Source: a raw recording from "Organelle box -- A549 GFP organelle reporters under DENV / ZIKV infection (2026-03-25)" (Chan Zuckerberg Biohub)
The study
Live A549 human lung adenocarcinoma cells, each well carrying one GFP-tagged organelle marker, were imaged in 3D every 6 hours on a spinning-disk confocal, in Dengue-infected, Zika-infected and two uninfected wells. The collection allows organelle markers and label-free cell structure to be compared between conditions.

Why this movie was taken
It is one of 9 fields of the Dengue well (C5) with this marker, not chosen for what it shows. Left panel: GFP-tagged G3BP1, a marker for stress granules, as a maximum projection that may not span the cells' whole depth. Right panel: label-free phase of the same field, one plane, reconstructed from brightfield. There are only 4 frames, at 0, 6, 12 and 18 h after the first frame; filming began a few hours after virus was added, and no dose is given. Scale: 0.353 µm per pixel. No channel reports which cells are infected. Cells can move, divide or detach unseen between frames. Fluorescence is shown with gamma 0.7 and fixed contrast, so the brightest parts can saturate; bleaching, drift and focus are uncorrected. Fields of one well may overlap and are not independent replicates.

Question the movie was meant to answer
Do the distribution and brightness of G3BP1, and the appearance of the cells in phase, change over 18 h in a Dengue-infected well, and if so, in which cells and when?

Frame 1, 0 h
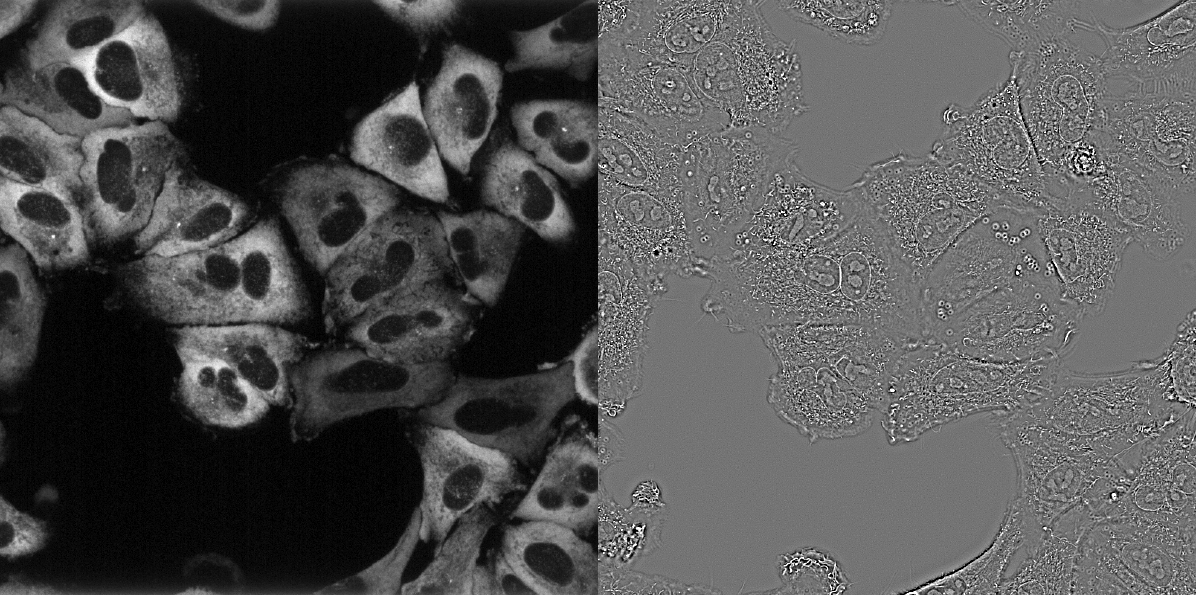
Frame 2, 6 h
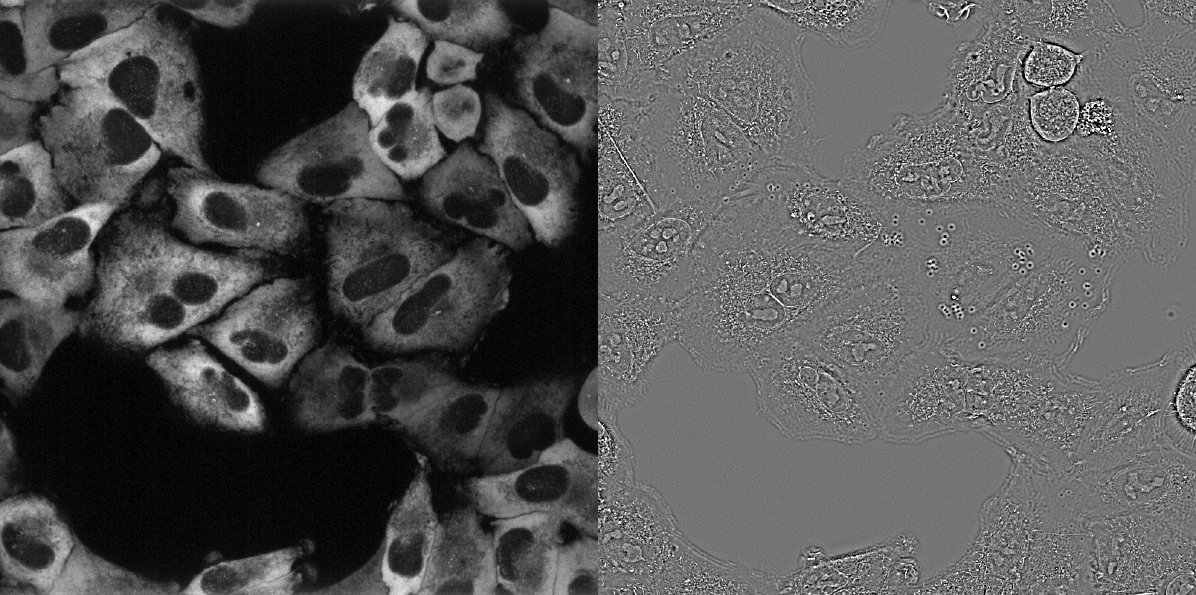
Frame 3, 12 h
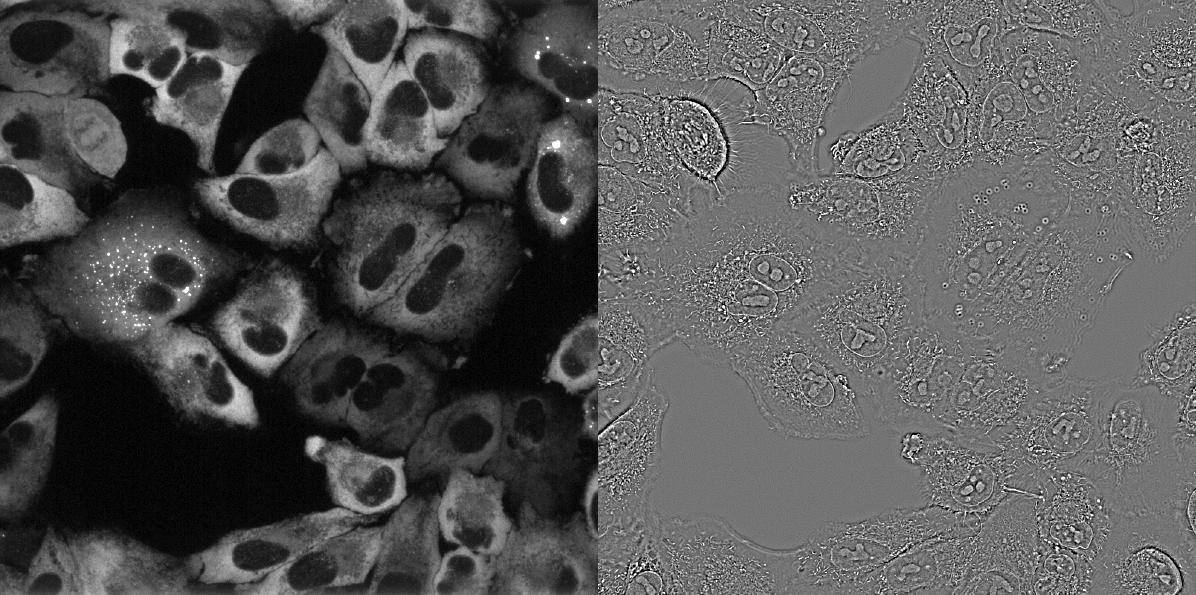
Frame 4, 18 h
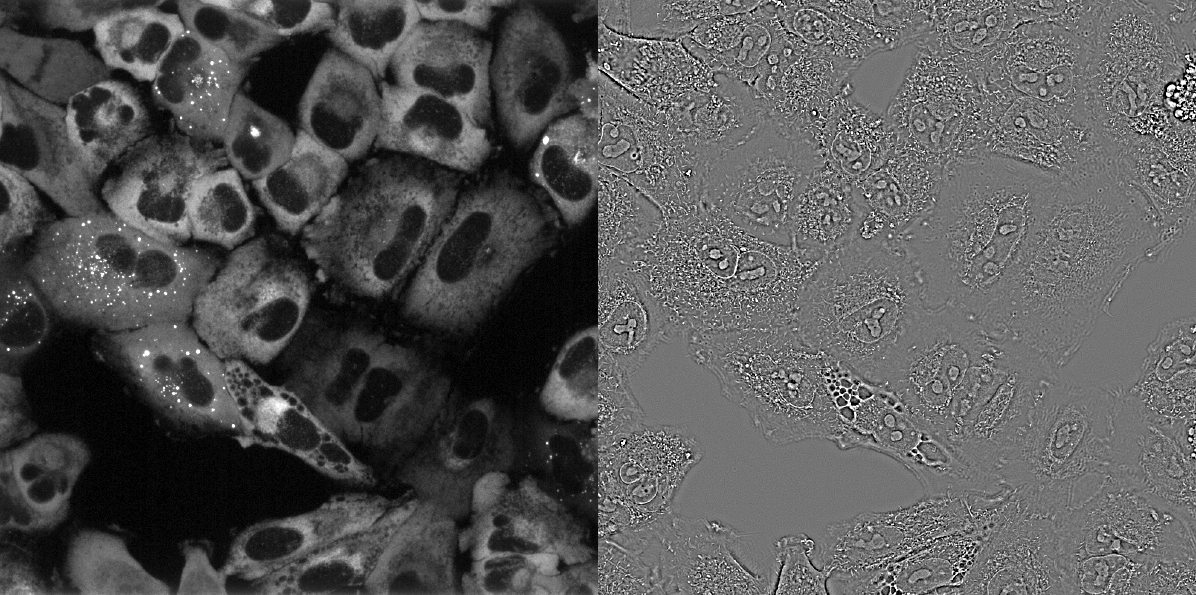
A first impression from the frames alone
The diffuse G3BP1 pool changes texture, from mottled to smooth, in cells that condense. At 6 h the binucleate cell has the same grainy G3BP1 as its neighbours, with a mottled periphery and dark organelle-like gaps. At 12 and 18 h the G3BP1 between its condensates is even and glassy. At 18 h the lower neighbour, the top cell and the single-clump cell look the same, while condensate-free interphase neighbours stay mottled. At 12 h the lower neighbour already had faint specks but was still fairly mottled, so smoothing may follow first assembly. Recruitment alone should dim the pool without necessarily removing its texture. One guess is that G3BP1 is released from mRNA, polysomes or ER-associated complexes as bulk mRNA is lost, leaving a freely mixing pool. Rounding or thickening of the cell, or organelle rearrangement, could also smooth a projection. Texture could serve as a second readout of the switched state, even where granules are few.

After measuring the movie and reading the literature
Cytoplasm turns smooth in cells forming G3BP1 granules
In a dengue-treated well, most lung cells that form many bright G3BP1 granules show unusually even G3BP1 between them, but some granule-free cells do too, and neither the cause nor an effect of cell thickness could be tested.

What could not be tested comes first: the images are maximum projections with no cell height, RNA, ER or infection marker, so why the cytoplasm looks smoother is open. That it does is measured.

G3BP1 normally gives A549 cytoplasm a mottled look, with dark gaps and brighter flecks. In the Dengue well, most cells with many bright G3BP1 puncta lose it. The binucleate cell is coarse at 0 and 6 h and more even at 12 and 18 h (0.073, 0.084, 0.056, 0.046), while the large pair at right stays mottled in the same frames. The lower neighbour goes 0.065, 0.053, 0.033. At 12 h it has faint specks and intermediate texture, which cannot order smoothing and assembly. The top and single-clump cells are smooth at 18 h, but were not followed earlier.

Over two Dengue fields at 18 h, 10 of 10 hand-outlined granule cells are smooth against 2 of 13 puncta-free cells. The automated count is less tidy: 13 of 19 granule cells, 24 of 116 puncta-poor cells in Dengue fields, 11 of 72 uninfected cells. All Dengue fields are one well. Zika is unproven: 7 of 10 by hand, 5 of 15 automated. DENV_6 has too few granule cells, and its few puncta-rich windows are mottled.

Dimming and masking do not explain it: windows of equal brightness halve in texture, and a transferred mask hardly changes mottled cells. Uninfected texture does not fall with time. The smooth state is not specific, however: mitotic cells, some uninfected interphase cells and a dim puncta-free cell share it.

Projection is the strongest rival. Simulated projection of six layers of the binucleate cell's own early texture gives 0.045, the value seen. It would also brighten the cell, which instead dimmed, and footprints did not shrink, but loss to puncta and unknown height prevent exclusion.

The favoured biological reading, only slightly ahead, is a change in what G3BP1 binds. In A549, RNase L activation destroys cytoplasmic mRNA, and G3BP1 enters the nucleus; about half of dengue-infected cells do not activate that decay (PMC9651596). Nuclear/cytoplasmic G3BP1 rose from 0.14 to 0.42 in the binucleate cell and is higher in granule cells. Yet the lower neighbour shows no nuclear rise, and texture and nuclear ratio are uncorrelated across infected-well cells. PKR-driven polysome run-off would fit as well; polysome collapse makes cytoplasm more fluid elsewhere (PMC10312499). I found no report of G3BP1 texture as a readout. Single planes, an ER marker, poly(A) FISH and RNase L knockout would decide.

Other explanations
1. Projection geometry: thicker cytoplasm or rearranged organelles fill dark gaps in a maximum projection (about 40%, including virus-driven ER remodelling). For: simulated maximum projection of the binucleate cell's own 6 h texture falls from 0.085 (one layer) to 0.051 (four) and 0.045 (six), enough to reproduce the result; mitotic cells are smooth; phase texture is higher in granule areas (40 vs 29 at 18 h), so organelles persist while their dark imprint goes. Against: six layers should brighten it 1.28-fold, whereas brightness fell 0.339 to 0.238, though loss to puncta and spreading could hide that; hand-drawn footprints did not shrink (binucleate 2097, 2456, 1958; lower neighbour 649, 892, 1265 square microns at 6, 12, 18 h); no rounding in phase. Several independent layers is an assumption; height is unknown. Not excluded.
2. Focus, bleaching, compression, dimming or masking alone (under 5%). Against: matched brightness, mottled neighbours in the same frame, mask control, no fall in controls. A mild field-wide smoothing at 18 h may contribute in the main movie.
3. Recruitment into puncta alone (about 10%): lowers the mean but need not lower normalised texture; insufficient by itself unless flecks are preferentially drawn in.

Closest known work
Nearest: PMC9651596 (passages opened). A549, RNase L activation by poly(I:C) moves RNA-binding proteins including G3BP1 to the nucleus and cuts cytoplasmic poly(A) RNA; dengue-infected cells assemble RNase L-dependent bodies, about half do not activate RNase L decay; PABPC1 was followed. Same: cell line, protein, virus, heterogeneity, nuclear shift. Left as new: a texture change of the unassembled cytoplasmic G3BP1 in live cells; a keyword look for diffuse, reticular, texture, homogeneous or uniform found no such result (figures not seen).
PMC7008361 (passages opened): small RNase L-dependent bodies, live GFP-G3BP1, FRAP in the bodies; no measure of the pool between them in the passages read.
PMC10312499 (passages opened): polysome collapse and mRNA condensation raise mesoscale particle diffusion in yeast and U2OS; no virus, no G3BP1 texture in passages read.
PMC8177694 (passages opened): dengue, RNase L and mRNA export block, cell-to-cell variation; no texture in passages read.
PMC6203436 (abstract opening only): mRNA decay drives RNA-binding proteins to the nucleus.

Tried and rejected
First texture map was dominated by cell edges; first window measure left too few windows per cell; both replaced by a check. Automated nuclei missed many granule cells and drew false outlines; used as a less subjective cross-check. Rejected as sole causes: dimming, masking, whole-frame blur, rounding. Tested and failed: coupling of texture to nuclear G3BP1; use of smoothness as a specific marker (11 of 72 uninfected cells smooth); clear repeat in Zika by the automated count; exclusion of the maximum projection as the cause (the simulation in a check reproduces the effect size).

